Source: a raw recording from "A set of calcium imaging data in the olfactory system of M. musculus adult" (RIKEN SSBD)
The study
Two-photon GCaMP imaging in living adult mice of olfactory sensory neurons and of mitral/tufted cell dendrites in olfactory bulb glomeruli, during controlled nasal airflow and odor presentation. Series vary airflow rate, odor, dilution, and periodic versus continuous airflow. Each movie is one trial.

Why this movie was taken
It is trial 4 at airflow rate 300 (probably mL/min) in field anterior3, in a series that includes other rates such as 100. No odor is named for it. It shows mitral/tufted dendrites in glomeruli; GCaMP brightens when calcium rises (variant and mouse line not given). Both panels show the same 509 x 509 µm field, 1.99 µm per pixel. Left: gray fluorescence. Right: dF/F against the 0-9 s mean; black no change, red +30%, yellow +80%, white +150% or more (clipped), blue -25%, cyan -50%. 104 frames, 0.429 s apart, cover 0.0-44.2 s of a 45 s recording. Stimulus times are not recorded; onset near 13 s is only inferred from sampled trials of the series, and the end is unknown. Frames are 3-frame running means, blurred for dF/F, without motion or bleaching correction. Sniffs cannot be resolved; flicker or banding may be aliasing.

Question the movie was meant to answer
Does calcium in mitral/tufted dendrites change during nasal airflow at this rate, and if so where, when and in which direction?

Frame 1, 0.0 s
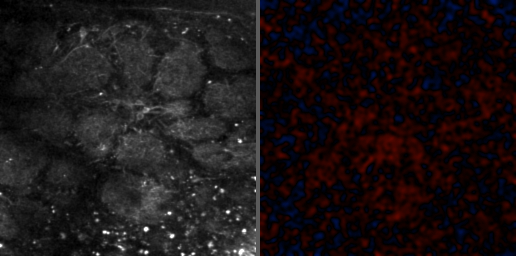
The mitral and tufted cells, the bulb's output neurons, are at rest or ticking over at a low level, their apical dendrites packed into a mosaic of glomeruli. GCaMP in these tufts outlines about a dozen rounded territories, many around 80-100 µm across, separated by darker seams where periglomerular cells and other unlabelled tissue probably lie. Thin bright processes running along and between glomeruli are probably dendrites; the compact bright spots, densest near one edge, could be small somata, cut processes or autofluorescent deposits.

In other work, sensory neurons expressing one odorant receptor converge on one or a few glomeruli per bulb and release glutamate onto these tufts, while local interneurons restrain both sides. Calcium therefore reports excitation minus inhibition. Airflow can matter even without a named odor, because many olfactory sensory neurons also respond to mechanical pressure; this trial asks whether flow at 300 shifts tuft calcium, and in which direction.

For now dF/F is mostly a fine mix of small rises and falls that ignores glomerular borders. One central glomerulus sits slightly above its 0-9 s mean, which could be spontaneous activity or early bleaching. Since this frame belongs to the baseline, near-zero values say little about absolute calcium.

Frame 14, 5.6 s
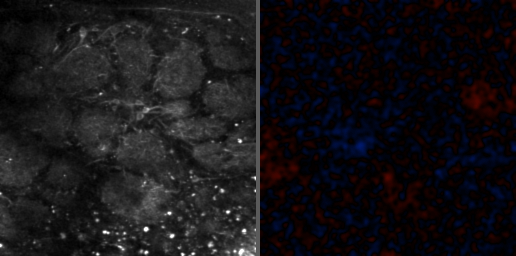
The tufts are still in the pre-stimulus baseline, but individual glomeruli now fluctuate separately. By 5.6 s calcium is slightly raised in one glomerulus at a side margin of the field, in another at the opposite margin, and in part of the large glomerulus beside the field of bright spots. A glomerulus near the centre has dipped, although part of it was above its mean at 3.9 s. All these changes are small, a few percent when averaged over a glomerulus, and brief.

Dendrites within a glomerulus share sensory input and are coupled in other work, so patches of roughly glomerular size suggest shared spontaneous or breathing-linked drive, with inhibition possibly shaping the dips. Slow sampling could alias a breathing rhythm into such swings. Their opposite signs argue against uniform bleaching, and the anatomy holds still, though slight focus shifts remain possible.

The broader elevation at the start had largely faded within about a second, so it was not sustained activity. These swings set the background that any airflow response must exceed.

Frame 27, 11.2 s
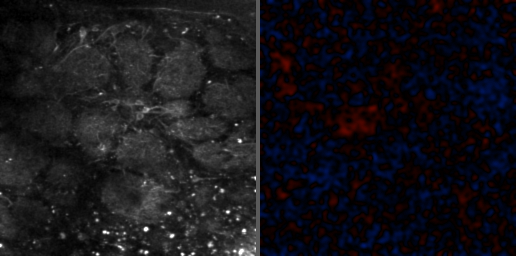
The tufts still show brief, shifting calcium fluctuations rather than a sustained response, as expected if airflow starts near 13 s. The raised glomerulus at one margin had subsided by 7.3 s, when most of the field sat slightly below its mean. By 8.6 s calcium was weakly up across much of the field, most clearly in one large glomerulus near the superficial dendrites. The near-central glomerulus that dipped at 5.6 s is raised at 10.3 s and partly still at 11.2 s, while the opposite-margin glomerulus has gone from above to below its mean. All stay below about +30%.

These reversals fit transient input balanced by inhibition, not fixed "excited" and "suppressed" glomeruli. The field-wide swing could reflect shared breathing-linked drive, though slight focus or brightness changes would look similar. At 11.2 s the central rise ends along a straight horizontal edge inside the glomerulus, so line-by-line scanning probably caught a fast change partway, rather than a true subglomerular compartment.

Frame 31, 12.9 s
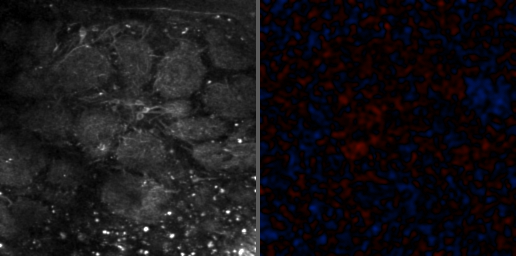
The tufts remain in the fluctuating regime seen in the baseline, with no clear airflow response by 12.9 s. Calcium in the near-central glomerulus fell back by 11.6 s, then rose weakly again from 12.4 s, strongest at its lower end. A faint elevation has also spread through neighbouring glomeruli since 12.0 s, still well under +30%. This could be the first hint of flow-evoked input, but the field-wide swing at 8.6 s was similar, so spontaneous or breathing-linked drive explains it equally well.

The glomerulus at the opposite margin moves the other way: its dip nearly vanished at 12.0 s and returned as a compact, glomerulus-sized decrease by 12.9 s. A small glomerulus below and to the side of the central one was slightly low until 12.0 s and has since recovered. Such local dips probably reflect less sensory drive or more interneuron inhibition; calcium alone cannot separate the two.

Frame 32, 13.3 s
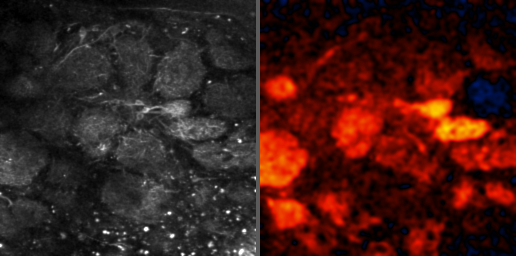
Airflow-evoked excitation has probably reached the bulb. Within about one frame, calcium rises in a distinct subset of glomeruli, far beyond the baseline swings. Two adjacent elongated glomeruli lead at about +60-80%, with thin processes entering one of them also brightening, consistent with calcium entry along active dendrites. Several glomeruli near the opposite margin and the near-central glomerulus rise more moderately, nearly filling their outlines. That fits the shared sensory input and coupling within each tuft.

The response is selective: the upper row and the large glomerulus beside the bright spots change little, probably because their sensory neurons respond less to flow. The persistently dipping marginal glomerulus stays below baseline as its neighbours rise, so interneuron inhibition is plausible, but its dip began earlier. These opposite signs, in stable anatomy, argue against a focus shift. Weak rises between glomeruli may be out-of-focus dendrites. Because frames are averaged over three, true onset could differ by about one frame, and the step is probably sharper than shown.

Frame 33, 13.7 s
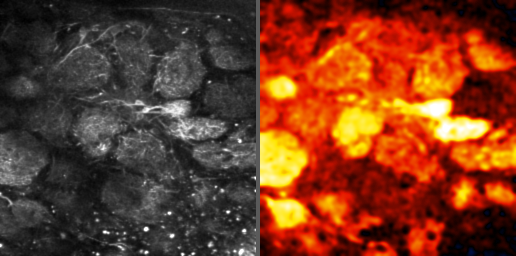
Excitation strengthens and spreads to more glomeruli within one frame, so the tufts are probably still on the rising phase of the airflow response. The two leading elongated glomeruli reach roughly +150%, near the display limit. The near-central glomerulus and several at the opposite margin climb to around +80% or more, filling their outlines as expected if each tuft shares its sensory input.

The upper row now joins at roughly +40-70%, as does the dendrite skirting one of its glomeruli, so my earlier description of that row as little affected held only at onset. Weaker or slower sensory drive could explain its lag, but so could line-by-line scanning if onset fell mid-frame. Frame averaging also stretches the rise.

The large glomerulus beside the bright spots still responds weakly. The dipping marginal glomerulus returns to about baseline or just above, weakening the case for flow-evoked inhibition there, although out-of-focus signal from active neighbours could mask suppression. Such spillover probably also contributes to the rise between glomeruli.

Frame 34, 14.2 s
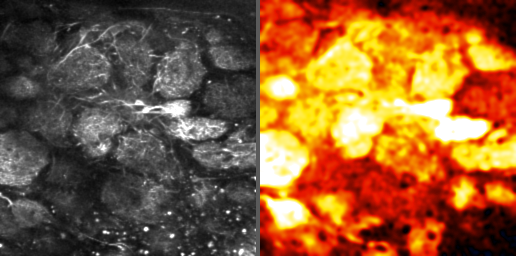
Excitation is still building across the mitral/tufted tufts, and more strongly driven glomeruli have now reached the display limit. The two leading glomeruli, the thin processes running into one of them, most of the near-central glomerulus and several at the opposite margin are at or near +150%, so their true peaks and ranking can no longer be read. The upper row climbs to roughly +80-110%, narrowing its apparent lag. That fits onset partway through a scanned frame better than much slower input, though weaker drive remains possible.

The response is broad but graded. The large glomerulus beside the bright spots and the formerly dipping one reach only about +20-30%, similar to the tissue between glomeruli, so out-of-focus light may supply much of their rise. Net suppression is not visible in either, though inhibition could still limit them. Three-frame averaging alone would stretch an abrupt step over about this long, so the next frames should show whether calcium really keeps rising.

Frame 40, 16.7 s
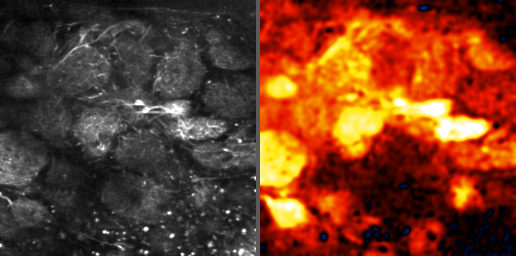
The mitral/tufted response peaks at about 14.6-15.0 s and then becomes selective, as calcium clears from glomeruli at different rates. The rise outlasts what three-frame averaging alone would add to an abrupt step, so calcium, or the sensor's report of it, was still building.

Several glomeruli, including the large strong marginal one, already decline at 15.0 s while the large upper-row glomerulus is still at its peak. The glomerulus beside the near-central one then loses most, dropping from about +60% to +12%. The upper row retreats to about +30-70%, while the near-central glomerulus and the strong marginal ones stay around +90-115%. The two leading glomeruli remain largely at the display limit, hiding any early decline.

A shared decay of sensor or brightness would not produce such unequal fractional losses. Receptor-neuron adaptation or growing interneuron inhibition could truncate input glomerulus by glomerulus, but airflow may also have ended. The large glomerulus beside the bright spots returns to about +5%. The formerly dipping one peaked at about +55%, more than twice the tissue between glomeruli, so it was itself excited late rather than suppressed; it still holds about +27%.

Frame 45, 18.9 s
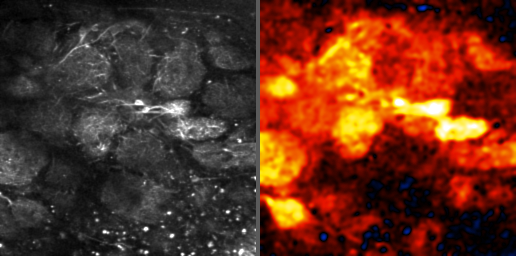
The mitral/tufted tufts settle from the early peak into a sustained, uneven plateau. Most further loss comes before about 17.6 s: from 16.7 to 18.9 s the large strong marginal glomerulus falls from about +90% to +65%, and a small glomerulus among the bright spots from about +80% to +40%. The near-central glomerulus loses a similar share by 17.6 s but then holds at about +85%. Of the leading pair, one has clearly dropped below the display limit, while the other's core stays at or near it.

The large upper-row glomerulus and the striped one below the leading pair barely decline. Elevation several seconds after onset suggests that drive continues, so my suggestion that airflow had ended looks less likely, although slow sensor kinetics or afterdischarge could contribute. Receptor adaptation or interneuron inhibition probably scales the input down differently in each glomerulus.

Part of the large glomerulus beside the bright spots is slightly below baseline from 17.6 s onward. Mild inhibition is possible, but nearby non-glomerular tissue dips too, so bleaching or focus drift is not excluded.

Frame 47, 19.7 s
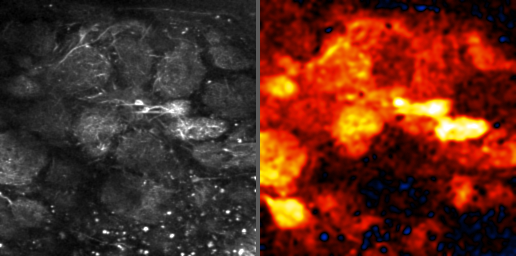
The tufts remain excited, but the plateau is sagging slowly, and the decline now includes glomeruli that had been holding steady. The large upper-row glomerulus slips from roughly +60-70% to +45-55%, and the striped one below the leading pair also fades. The near-central glomerulus eases toward +65-75%, its lower end staying weakest. The lower member of the leading pair holds near the display limit, as does a compact bright body among the processes entering the other, possibly a tufted cell soma or a thick dendrite.

The losses are gradual, without the sharp drop expected if drive stopped at once, so slow receptor adaptation or mounting inhibition under continuing airflow is probable. A weak phase of a breathing-linked cycle is also possible, given the size of the baseline swings.

Below-baseline patches in the large glomerulus beside the bright spots grow slightly but still extend beyond its border, so they do not establish glomerulus-specific inhibition.

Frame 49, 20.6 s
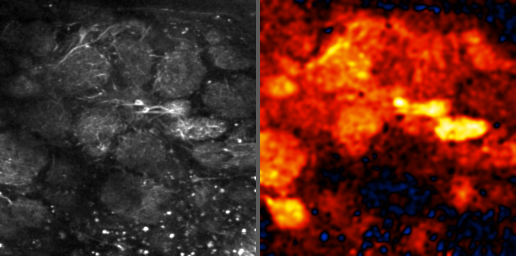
The strongly driven tufts now lose calcium faster, while weakly driven ones edge up, so the plateau is becoming more even across glomeruli. Within about a second the near-central glomerulus falls from roughly +70% to +50%, and the small marginal one beside the upper row from about +77% to +60%. The other strong marginal glomeruli also decline. Even the lower leading glomerulus drops below the display limit, leaving the compact body beside its partner among the brightest structures.

The large upper-row glomerulus recovers from about +45% to +53%, and its neighbour and the weak glomerulus at the opposite margin rise by 5-7 percentage points. That divergence argues against uniform bleaching or a simple common offset of drive. Receptor adaptation or activity-dependent inhibition, strongest where input was greatest, is probable. A breathing-linked swing could contribute, because the upper rise also includes tissue between glomeruli.

The below-baseline patch in the large glomerulus beside the bright spots is now more continuous, but it averages only 1-2% and similar dips occur elsewhere, so drift remains possible.

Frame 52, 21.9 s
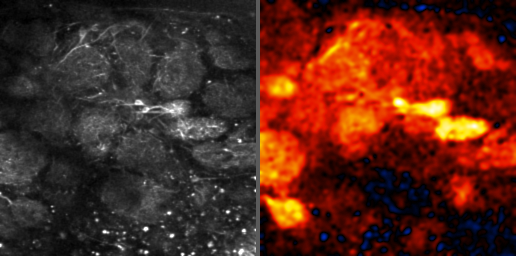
The fast loss of calcium in the strongly driven tufts stops and partly reverses, while the upper row now gives way. The upper leading glomerulus brightens again, its core approaching the display limit by 21.9 s, and its partner's core rises slightly. The small marginal glomerulus beside the upper row recovers to about +70-80%, and the near-central one steadies at about +50-60%. Meanwhile the large upper-row glomerulus slips from about +50-60% toward +40-50%, although the bright dendrite along its edge stays elevated.

This reversal weakens my earlier reading that adaptation or inhibition was progressively evening out the plateau. Slow swings in breathing-linked drive or its aliasing, differing in phase between glomeruli, probably ride on a sustained response. Continued elevation of the strongest glomeruli suggests input persists.

The below-baseline patch in the large glomerulus beside the bright spots breaks up and re-forms between frames, without steady deepening, so specific inhibition there remains unproven.

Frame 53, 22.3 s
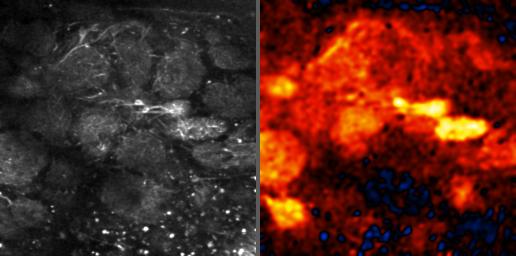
The weakly driven tufts of the upper row keep losing calcium while the strongest glomeruli hold. By 22.3 s the round glomerulus above the leading pair and its neighbours toward the margin have slipped by roughly 5-10 percentage points, to about +15-30%. The large upper-row glomerulus also fades slightly, though the dendrite along its edge stays elevated. The leading pair and the compact body beside the upper member remain near the display limit, with only a marginal loss in the upper one's core, and the near-central and strong marginal glomeruli barely change.

This selective persistence fits continuing input to the strongest glomeruli, while weaker drive fades or inhibition outweighs it in the upper row. Because the drop is small and also affects tissue between glomeruli, less out-of-focus light or a breathing-linked swing could contribute. The below-baseline patch in the large glomerulus beside the bright spots does not clearly deepen, so inhibition there remains unproven.

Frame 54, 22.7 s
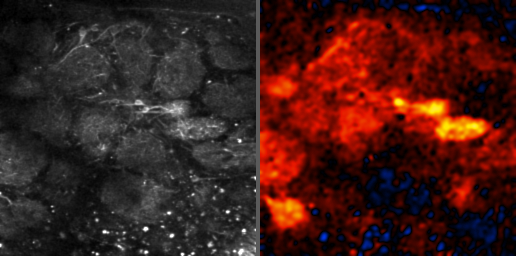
The strongly driven tufts are probably still on their plateau, while the weakly driven ones keep losing calcium. The average shown at 22.7 s suggests a synchronous drop of about a third in nearly every excited glomerulus, but one of its three images already looks at rest everywhere. Allowing for that image, the newest response image still has the leading pair at about +100-110%, the compact body at about +125%, the near-central glomerulus at about +50% and the small marginal one beside the upper row at about +60%, close to their levels a second earlier.

The genuine decline is selective. The round upper-row glomerulus eases to about +12%, the striped one below the leading pair to about +20%, and the large strong marginal glomerulus to about +35%. The strong marginal glomerulus near the bright spots does not fall. This fits weakening drive or stronger inhibition where input is modest, with input to the strongest tufts persisting; a breathing-linked swing could contribute.

Withdrawal of a shared input is therefore not yet shown. Below-baseline patches extend only slightly, still without following glomerular borders, so rebound inhibition is not established.

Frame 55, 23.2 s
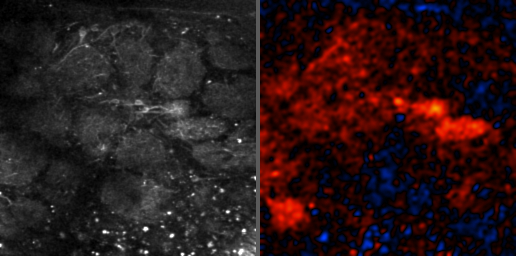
The tufts' true state at 23.2 s cannot be read, because only one of the three averaged images still shows the response and the other two are copies of a single resting-like image. The apparent fall of the near-central glomerulus to about +11%, the leading pair and compact body to about +30-50%, and the strong marginal glomeruli to about +12-25% is what that mixture would give if the last response image remained at plateau level. It does not measure how quickly calcium left the dendrites.

The change itself is much larger than the plateau swings and affects every excited glomerulus, so loss of a shared input remains likely, probably about 9-10 s after the response began. A simple breathing-linked trough would be an unlikely cause. But equal fractional loss cannot be used as evidence here, because mixing with one resting image would create it.

Below-baseline patches appear around the weakly responding central glomeruli and near the margin beside the leading pair. They come largely from the repeated resting image; their loose borders leave mild inhibition, drift or bleaching possible.

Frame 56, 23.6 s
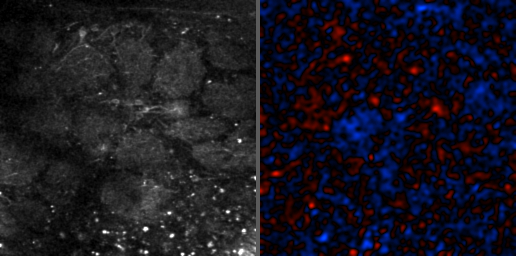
The tufts appear at rest, and the near-central glomerulus sits below its baseline mean, but this view comes from one stored image repeated three times rather than from three new scans. The leading lower glomerulus and the strong marginal ones are at baseline, the upper leading glomerulus averages about +16% around a brighter core, and one glomerulus beside the near-central one is faintly raised at about +4%.

Three equal steps lead from the plateau to this image, exactly as averaging across one substituted image would produce. They do not show input stopping within a frame or calcium clearing that fast, and sensor unbinding cannot be judged. Even fast GCaMP variants have half-decay times of roughly 0.1-0.3 s for visual responses in other work (PMC10060165). The loss of calcium is probably real, but its time course falls where no new response images were stored.

The near-central dip, about 9% below its mean across the glomerulus, roughly matches that glomerulus's outline, making it a candidate for post-excitatory inhibition or reduced tonic drive. It rests here on a single image, and weaker dips elsewhere leave bleaching, drift or a breathing-linked swing possible.

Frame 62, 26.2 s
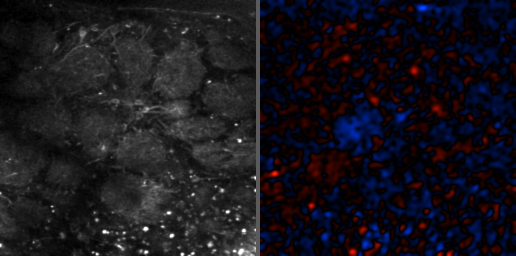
The tufts are back near rest when new scans resume, and the clearest remaining signal is a calcium deficit in the near-central glomerulus. The same image is repeated until new scans return, at about 25.7 s for the lower half of the field and 26.2 s for the upper half. So the excited tufts lost their calcium somewhere within a gap of about 3 s after 22.7 s, and whether it fell abruptly or decayed gradually is unknown.

The new scans confirm the near-central dip at about 8% below its mean, still roughly filling its outline, while the weaker dip at the margin beyond the leading pair shrinks. Post-excitatory inhibition or reduced tonic sensory drive is possible. Its glomerular shape argues against uniform bleaching, though a local focus shift remains possible.

The upper leading glomerulus averages about +16% in the repeated image and +10% by 26.2 s, perhaps the tail of its residual calcium or a small shift of a bright structure. The glomerulus beside the near-central one returns close to baseline. A small glomerulus below it starts to rise, to about +4%, within the baseline swings, so spontaneous or breathing-linked input is enough to explain it.

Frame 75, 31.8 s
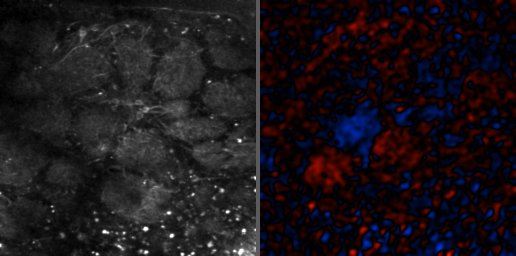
The mitral/tufted tufts show no new flow-like response but settle into an uneven resting state, with neighbouring glomeruli holding opposite calcium levels for seconds. The near-central glomerulus stays about 8-10% below its mean throughout, now about 9 s after the last plateau image. Reduced tonic sensory drive or prolonged interneuron inhibition would fit better than a brief afterpotential.

The small glomerulus below it climbs to about +11% by 27.0 s, wavers, and is still near +9% at 31.8 s. That persistence goes beyond the brief baseline swings I used to explain it at 26.2 s; ongoing spontaneous input or release from lateral inhibition is possible. The glomerulus on the near-central one's other side rises last, faintly from about 29-30 s and to roughly +6% at 31.8 s, while the dip at the margin beyond the leading pair gives way to a weak rise of up to about +5%.

These independent, glomerulus-shaped changes argue against uniform bleaching. The tissue has also moved by a fraction of a micrometre from its baseline position, so a local focus contribution remains possible.

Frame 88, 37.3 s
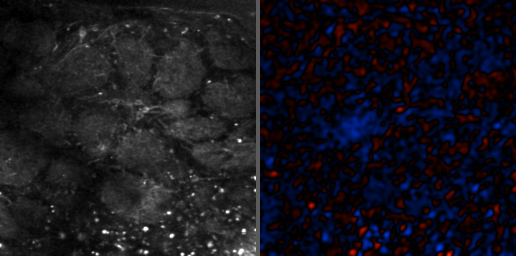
The tufts drift back toward quiet rest as the two raised glomeruli lose their extra calcium separately, while the near-central glomerulus stays low. The raised glomerulus on the near-central one's other side holds at about +5% through 32.6 s and is near baseline by 33.5 s. The small one below fades more gradually, to about +4% at 33.5 s and +3% at 34.3 s, and is indistinguishable from its surroundings by 36.5 s. Transient spontaneous input, separate for each glomerulus, probably explains both.

The near-central deficit, about 8-9%, outlasts them and is now more than 14 s past the last plateau image. Because its neighbours fell while it stayed low, release from its lateral inhibition, which I suggested for the small glomerulus, looks less likely. Such a long dip fits reduced tonic drive better than post-excitatory inhibition, although higher activity during the baseline or a local focus shift could also produce it. Its borders are softer at 37.3 s, amid weak decreases across much of the field, so mild bleaching or drift may now contribute.

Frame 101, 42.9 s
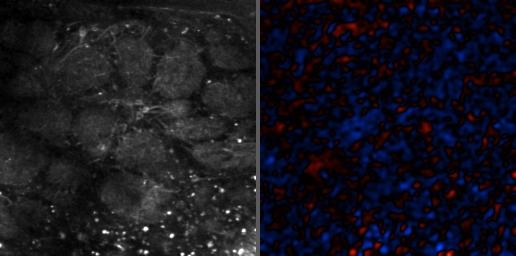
The mitral/tufted tufts stay near rest with no second flow-like response, and the small glomerulus below and to the side of the near-central one shows only brief activity. Its calcium rises by about 3% at 40.3 s, during a faint lift across much of the field, is gone by 41.2-41.6 s, and returns in part of it at 42.5-42.9 s. The first rise could be shared breathing-linked drive or a brightness change; the second, confined to that glomerulus, is possibly spontaneous input. Both are within the baseline swings.

The near-central deficit persists, even during the field-wide lift, and only eases from about 8% to 6% by 42.9 s, some 20 s after the last plateau image; its patchier look is not recovery. Such duration still favours reduced tonic drive, or unusually high activity during the baseline, over post-excitatory inhibition. Adjacent rises and falls along fine dendrites betray slight tissue displacement, about half a micrometre in each direction since the baseline, so a focus contribution to the deficit remains possible.

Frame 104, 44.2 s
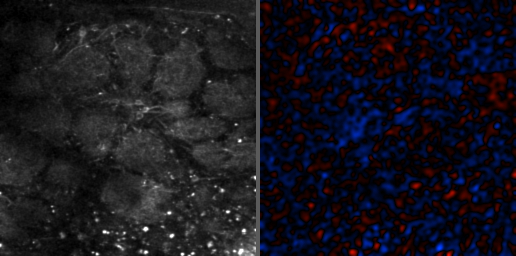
The mitral/tufted tufts end the trial near rest, with separate, weak activity in individual glomeruli and no second flow-like response. The small glomerulus below the near-central one loses its brief rise by 43.8 s, as expected of short spontaneous input. The marginal glomerulus that dipped before the response, by contrast, gains calcium: a rise along its upper border at 42.9-43.3 s extends into its interior by 43.8-44.2 s, taking it from about -3% to +3%. The border signal alone could be tissue displacement, but its inward spread makes weak spontaneous or breathing-linked input more likely. The rise remains within the baseline range, and the recording ends before it can be followed.

The near-central deficit is still about 7%. More than 20 s after the response, reduced tonic drive, high baseline activity or focus drift remain better explanations than post-excitatory inhibition. Overall, this trial shows strong, graded, mostly excitatory tuft responses from about 13 s to at least 22.7 s, probably driven by airflow; their offset was not imaged, and flow-evoked suppression remains unproven.

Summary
Mitral and tufted cells send apical dendrites into glomeruli, where sensory axons sharing a receptor excite them and local interneurons restrain them; GCaMP reports the resulting calcium. Until about 13 s the tufts fluctuated by a few percent, each glomerulus partly on its own. From 13.3 s calcium rose across most glomeruli, led by two adjacent elongated ones, and peaked at about 14.6-15.0 s. Strongly driven tufts reached the +150% display limit, while the glomerulus beside the bright spots rose only to about +25%. Calcium then fell unevenly to a plateau by about 18 s, which sagged and partly recovered, probably through receptor adaptation, inhibition or breathing-linked drive. The strongest tufts were still at about +50-125% in the image at 22.7 s. One resting-like image is then repeated until new scans return at 25.7-26.2 s, so calcium was lost within that gap at an unknown speed; the even steps from 22.7 to 23.6 s come from averaging with the repeated image. Afterwards the tufts stayed near rest, with weak separate activity and a small lasting deficit in the near-central glomerulus, but no second response.

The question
Calcium in mitral/tufted dendrites rises strongly but unequally from about 13.3 s to at least 22.7 s. The baseline (0-12.9 s), onset (13.3-14.2 s) and plateau (16.7-22.3 s) show this clearly; the offset (after 22.7 s, before about 26 s) was not imaged. The leading pair, near-central glomerulus and strong marginal glomeruli respond most; the upper row starts weaker, peaks above +100% in places, and keeps less. No glomerulus is convincingly suppressed during the response: the one dipping at onset later reaches about +55%, and below-baseline patches at 20.6 s are only 1-2% and ignore glomerular borders. A trial at rate 100 in the same field starts at the same time in the same leading glomeruli, supporting a timed flow stimulus, and peaks similarly but is nearly over by 19 s except mainly in the leading pair. There the lower leading glomerulus loses its last +40% gradually from 22.3 to 24.4 s, which suggests that flow ended near 23 s in both. The movie therefore answers where, when and which direction for the rise, but only partly whether airflow is the cause: stimulus times are unrecorded and odor is unstated. The wide spread fits other work in which airflow drove sensory axons in about half of glomeruli and mitral dendrites in about 80% (reviewed in PMC13116878). With one trial per rate, a rate effect on duration is only suggested.

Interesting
1. The near-central glomerulus, strongly excited at 13.7 s, is about 8-10% below its mean when new scans return at 26.2 s and about 7% below at 44.2 s. Tonic sensory drive may have decreased, or baseline activity was unusually high. Tissue displacement of about half a micrometre in each direction, with changed fine texture there, makes focus drift a serious alternative; the dip was milder at rate 100. Confidence is low. Repeated trials with a calcium-insensitive reference fluorophore and recorded respiration would test this.

2. Glomeruli decline at different rates: the one beside the near-central glomerulus falls from about +60% to +12% by 16.7 s, while the leading pair stays bright. Receptor adaptation, which explained glomerular habituation to odor in other work (PMC4585128), or local inhibition may differ between glomeruli. I am confident of the difference, not its cause. Imaging sensory terminals and tufts together, with and without GABA receptor block, could separate them.

3. A compact body beside the upper leading glomerulus still shows about +138% at 20.6 s, when the leading pair has fallen to about +100%, although it rose as fast as the near-central tuft. A tufted cell soma or thick dendrite may clear calcium more slowly, but it did not outlast the leading tufts at rate 100. Confidence is low; sparse labelling with faster volumetric imaging would identify it.

